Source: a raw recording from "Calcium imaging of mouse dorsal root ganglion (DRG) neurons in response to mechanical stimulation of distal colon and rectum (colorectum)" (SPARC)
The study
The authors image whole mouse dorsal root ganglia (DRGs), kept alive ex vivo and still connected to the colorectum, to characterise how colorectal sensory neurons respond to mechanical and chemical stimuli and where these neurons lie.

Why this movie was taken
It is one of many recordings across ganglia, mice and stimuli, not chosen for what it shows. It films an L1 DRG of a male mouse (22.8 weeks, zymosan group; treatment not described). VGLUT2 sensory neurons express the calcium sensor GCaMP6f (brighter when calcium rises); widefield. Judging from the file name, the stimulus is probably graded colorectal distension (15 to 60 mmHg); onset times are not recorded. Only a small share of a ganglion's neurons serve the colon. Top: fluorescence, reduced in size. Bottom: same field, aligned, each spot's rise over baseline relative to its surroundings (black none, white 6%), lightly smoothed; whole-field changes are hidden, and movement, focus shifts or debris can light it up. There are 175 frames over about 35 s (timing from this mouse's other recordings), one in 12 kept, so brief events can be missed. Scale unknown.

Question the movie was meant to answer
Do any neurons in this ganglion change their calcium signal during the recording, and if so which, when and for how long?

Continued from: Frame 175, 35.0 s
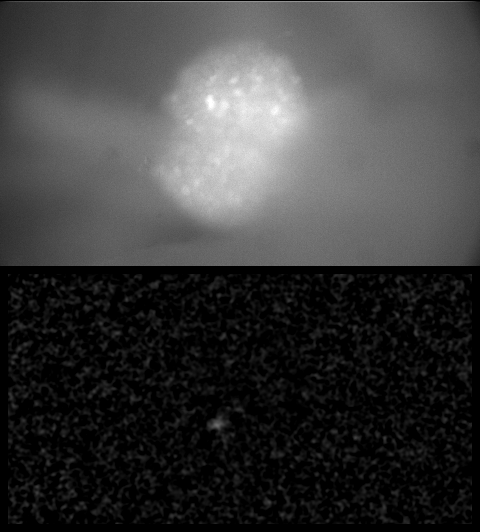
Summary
Colonic sensory neurons turn wall stretch into spikes. Spikes that invade the soma open calcium channels, and pumps and internal stores then clear the load, so GCaMP6f follows firing with a lag. Activity here was sparse, staggered and mostly in the lower lobe. A small marginal neuron began loaded and cleared over about 5 s. It rose faintly at 5.8–7.4 s, in overlapping bouts at 11.9–20.5 s, and again at 25.5–29.5 s, always at the same position. Its neighbour rose from 10.5 s, sagged slowly and faded by about 25 s. Another neuron fired abruptly from 21.5 s, peaked near 22.9 s, fell to half by about 25.9 s and was weak by 27.8 s. A fourth built up from 24.9 s, held until 29.6 s and was still raised at 35 s. A small cell below the waist fired at least five times. Prolonged signals probably reflect repeated spikes, but slow clearance may contribute.

The ganglion was also displaced three times for about 5 s or less, by growing amounts, after a barely detectable first drift. The returns came at about 10.5, 17, 23.4 and 30 s. The two large steps recur within 0.2 s in another distension recording of this ganglion and are absent during mucosal flow, so they probably mark timed pressure steps.

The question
Yes: five neurons change their calcium convincingly. The small cell below the waist is one neuron, active at about 14–16.3, 18.5–21.3, 24.1–25.9, 28.2–29.2 and 30.6–34 s. A sixth lower-lobe neuron probably fired once, at 28.4–29.0 s, and one upper-lobe neuron gave a weak transient at 8.6–10.1 s. Bouts last about 1–5 s, longer elevations 6 to about 14 s. The marginal neuron shows at 0.0, 15.7 and 25.9 s, its neighbour at 15.7 and 22.9 s, the abrupt responder at 22.9 and 25.9 s, the slow one at 27.8 and 35.0 s, and the small one at 24.9 and 32.0 s. The movie answers which and when clearly for these cells, less well for weak ones: the opening and closing signals are cut off, the display saturates, and movement disturbs some signals. It does not prove that distension caused any response.

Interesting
1. Some onsets follow the tissue steps: the marginal and slow neurons both brighten within a second of the largest one, and the slow one drops when the tissue returns. But the marginal neuron was loaded at the start, the neighbour began as the tissue settled, and the small cell fired before and after the last step. Stretch responses and spontaneous firing, perhaps sensitised by zymosan, may mix. Confidence is modest, from one trial. Repeat with logged pressure, without distension, and after cutting the colonic nerve.

2. The slow and small neurons, and the weak upper-lobe one, also fire in a recording of this ganglion made during mucosal flow. In lumbosacral ganglia, muscular-mucosal afferents answer both stretch and shear [PMC6513768]; spontaneously active cells would also appear in both. The match in position is good, the class a guess. That recording also shows active upper-lobe cells, so the lower-lobe bias here is not a fixed map. Alternate logged distension and flow on one focal plane.

3. Calcium courses differ between cells: one rises in about a second and loses most of its load within 5 s of its peak, while another builds over 2.5 s and lingers for 10 s. They may fire differently, or handle calcium differently, for example through store release. The difference is fairly clear, the mechanism a guess, and movement affected the slow cell's onset. Pair imaging with soma recordings, and deliver identical spike trains before and after blocking stores.

